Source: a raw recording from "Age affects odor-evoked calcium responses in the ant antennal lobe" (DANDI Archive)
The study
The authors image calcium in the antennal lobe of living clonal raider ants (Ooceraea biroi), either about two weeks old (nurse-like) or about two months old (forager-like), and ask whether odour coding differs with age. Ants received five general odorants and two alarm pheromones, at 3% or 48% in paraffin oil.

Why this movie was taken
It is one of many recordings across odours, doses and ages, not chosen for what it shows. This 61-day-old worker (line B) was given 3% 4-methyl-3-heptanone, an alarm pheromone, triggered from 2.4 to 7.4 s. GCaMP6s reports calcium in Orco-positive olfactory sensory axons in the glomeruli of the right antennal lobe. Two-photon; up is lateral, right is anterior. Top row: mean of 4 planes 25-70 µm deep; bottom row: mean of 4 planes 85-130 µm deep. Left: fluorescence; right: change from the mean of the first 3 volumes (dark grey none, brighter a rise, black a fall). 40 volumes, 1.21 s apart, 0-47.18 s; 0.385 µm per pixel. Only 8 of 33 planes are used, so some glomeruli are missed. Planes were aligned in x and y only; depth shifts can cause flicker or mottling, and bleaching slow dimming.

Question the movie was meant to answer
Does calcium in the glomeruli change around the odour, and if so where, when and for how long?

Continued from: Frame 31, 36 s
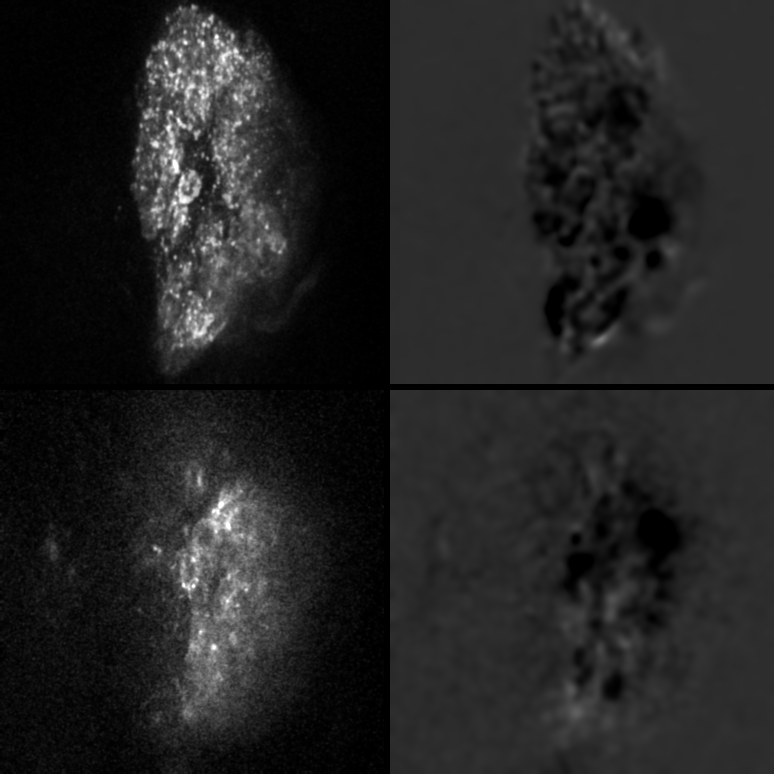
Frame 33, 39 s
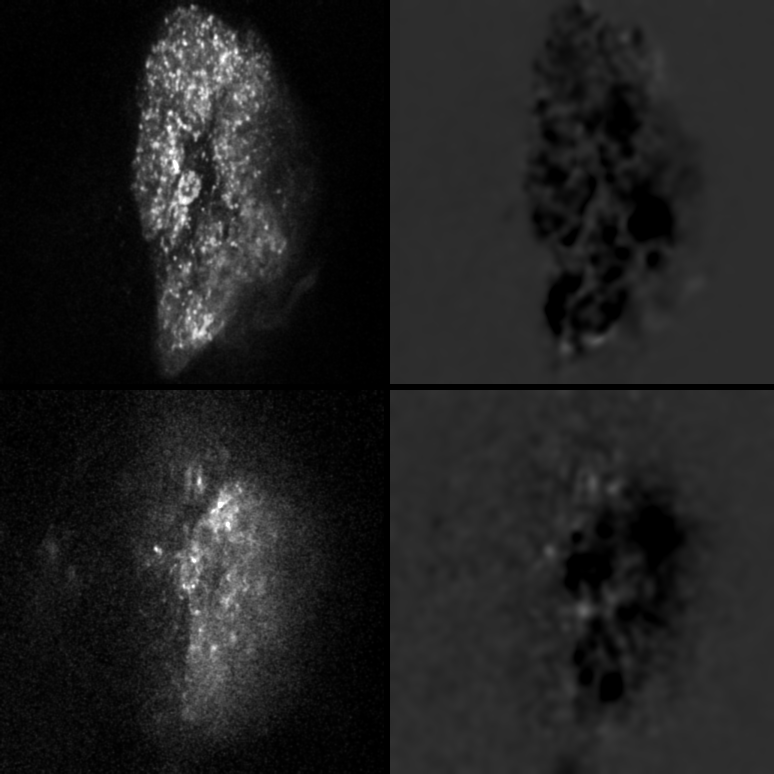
The sensory axons still show no rise linked to the pheromone, about 32 s after the valve closed, and the lobe is leaving the position it had regained at 36 s. The light streaks in the middle of the deep lobe and the haze at its medial end fade within one volume, and the shallow medial rim loses more than half its brightness with them. Changes together at both depths favour movement over axonal activity stopping in several places, although the outside strand stays clear at 38 s and only partly dims by 39 s, so the two depths do not move in step.

In the deep lobe, the fall beside the posterior ring-shaped glomerulus widens, as small rises appear just medial to that ring and in the cluster lateral to the lobe. These look like terminals changing depth rather than input filling a glomerulus.

The lasting anterior falls persist at both depths, but the deep one blends at its border with dimming neuropil around it. Tilt or defocus could cause such blurring, although a real calcium drop could lie underneath. The surrounding dimming spreads too fast for bleaching alone.

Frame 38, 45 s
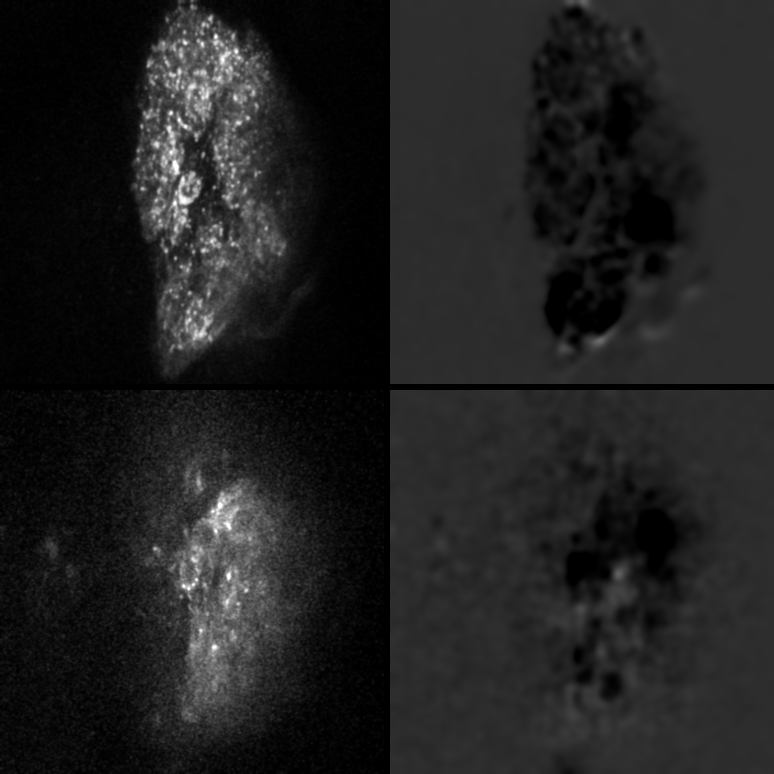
The sensory axons still show no rise tied to the pheromone, about 38 s after the valve closed, and tissue movement remains the main influence. The deep medial falls ease at 40 s, return within a volume and ease again at 45 s, too abruptly for calcium to be leaving and refilling many glomeruli in step. At 45 s the shallow medial falls instead join into one dark area between light edges, while a bright sliver at the lateral tip, back since 44 s, fits a lobe that shifts or tilts.

A small rise in the middle of the deep lobe appears at 42 s, holds at 44 s while its surroundings stay dark, then broadens as they recover. It lies about 12 µm lateral to the patch of 28-29 s, so it is not a repeat from the same terminals. Spontaneous firing in a few axons is possible, but sharper spots there suggest terminals coming into focus.

The deep anterior fall regains its rounded border at 40 and 45 s, so its blurring at 39 s was temporary. A lasting local calcium drop remains possible, as does lasting displacement.

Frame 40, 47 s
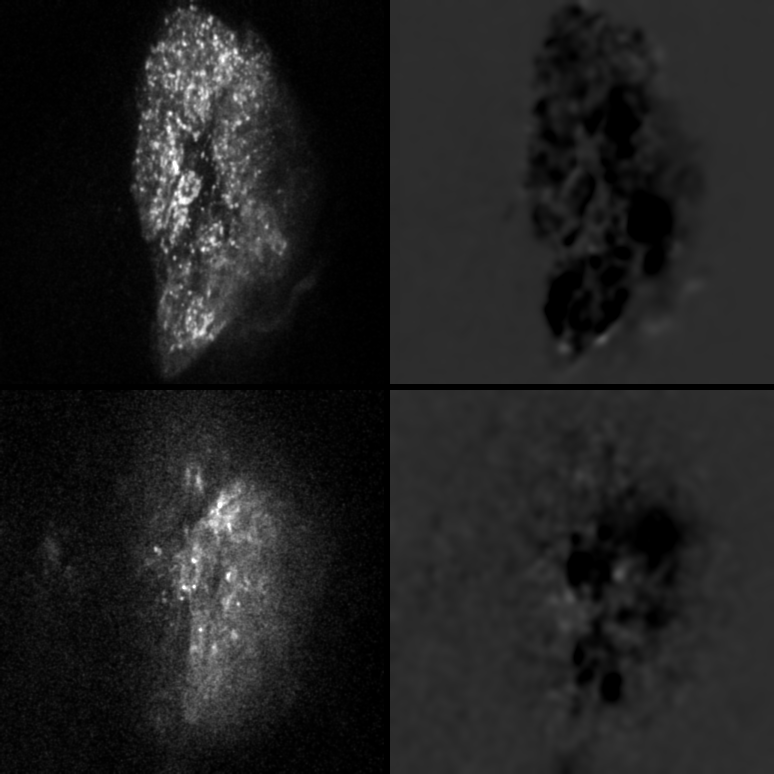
The sensory axons end the recording, about 40 s after the valve closed, without a convincing rise tied to the pheromone. In the deep lobe, medial falls spread at 46 s and remain at 47 s, while the rise in the middle shrinks to a small spot. The posterior ring-shaped glomerulus loses its outline and breaks into separate bright spots, and its posterior margin jumps to about a tenth above baseline within one volume. The margin that stayed raised through the odour pulse can therefore brighten long after it, when the ring visibly changes shape, which strengthens a depth shift as the explanation for both. In the shallow lobe, the lateral sliver fades and the smaller anterior fall enlarges toward its neighbour, which makes that smaller patch a poor sign of steadily quiet axons.

The larger shallow and the deep anterior falls persist to the end. Their axons may have lowered their tonic calcium, but lasting displacement is not excluded and neither fall is tied to the odour. This ant may still detect 3% 4-methyl-3-heptanone: responsive glomeruli could lie in unsampled planes, or weak input could be hidden by movement. One trial cannot address age.

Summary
Olfactory sensory neurons carry odour signals from the antenna to glomeruli in the antennal lobe. Spikes let calcium into their axon terminals, so GCaMP6s here reports input to the lobe, not its output. At 0 s the resting axons outline several ring-shaped glomeruli. By 2 s, before odour could plausibly have acted, the large medial ring in the shallow planes turns patchy, and its clean outline is still missing at 8, 21, 36 and 47 s. The tissue has probably shifted in depth and not fully returned.

During the pulse (2.4-7.4 s), no glomerulus fills with a convincing, sustained rise. Most small rises at 5-6 s disappear within about a second. One lasts: a streak about 8 µm long on the posterior margin of a deep ring-shaped glomerulus stays 10-30% above baseline from 4 to 19 s. It begins at 2 s, fluctuates, and reappears at 47 s as the ring changes shape, so it is probably a moving edge. Later rises, including one in the middle of the deep lobe at 28 s, come and go with changes in fine structure. Rounded anterior falls, clear in the shallow lobe by 6 s and in the deep lobe by 11 s, persist to the end. They could reflect lower calcium, displacement, bleaching or a mixture.

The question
The movie answers the question partly. I saw no convincing calcium rise tied to 3% 4-methyl-3-heptanone, so no response location or duration can be given. The frames at 5, 6 and 8 s are the key evidence: candidate rises fade while the valve is open, except the posterior margin, which has the right timing but the shape of an edge. The 21, 36 and 47 s frames show no convincing delayed rise. Another trial in this ant, with 3% ethylpyrazine, does show a compact rise of about 50% that starts near 10 s in the deep anterior lobe and lasts, so a change of that size would have been visible here. In that trial and in a repeat with this pheromone, the deep posterolateral cluster also brightens as the valve is triggered; its brief rise here at 6 s is therefore not evidence for this odour. Strong, sustained input to a well-sampled glomerulus is unlikely. Weak or brief input hidden by movement, input in unsampled planes, and a real calcium decrease all remain possible. One trial says nothing about age.

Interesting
1. The larger anterior shallow glomerular patch is about 8% above its baseline mean at 0 s, then sinks steadily, to about 35% below at 21 s and 44% at 47 s, while the shallow lobe as a whole loses about 18%. Its axons may have quietened, or it may have drifted out of the sampled depth while bleaching. Smaller falls of 10-20% occur there in this ant's other trials, with either odour, so pheromone-specific inhibition is unlikely to be the whole cause. Confidence in a calcium drop is low. Longer baselines, solvent-only trials and a calcium-insensitive marker with depth correction would separate these.

2. Several glomeruli appear as bright rims around darker centres. Sensory terminals may concentrate in the glomerular rim, as in honeybees, leaving the core to other neurons. Confidence is moderate that the rims are real, lower about the cores. Co-labelling projection neurons and synapses in fixed lobes would test this.

3. The lobe moves repeatedly, beginning before odour could act, while a strand outside it appears and fades. Muscle activity or haemolymph pumping may drive this. Confidence is high for movement, low for its cause. Faster imaging with recordings of body movements and heartbeat could identify it.

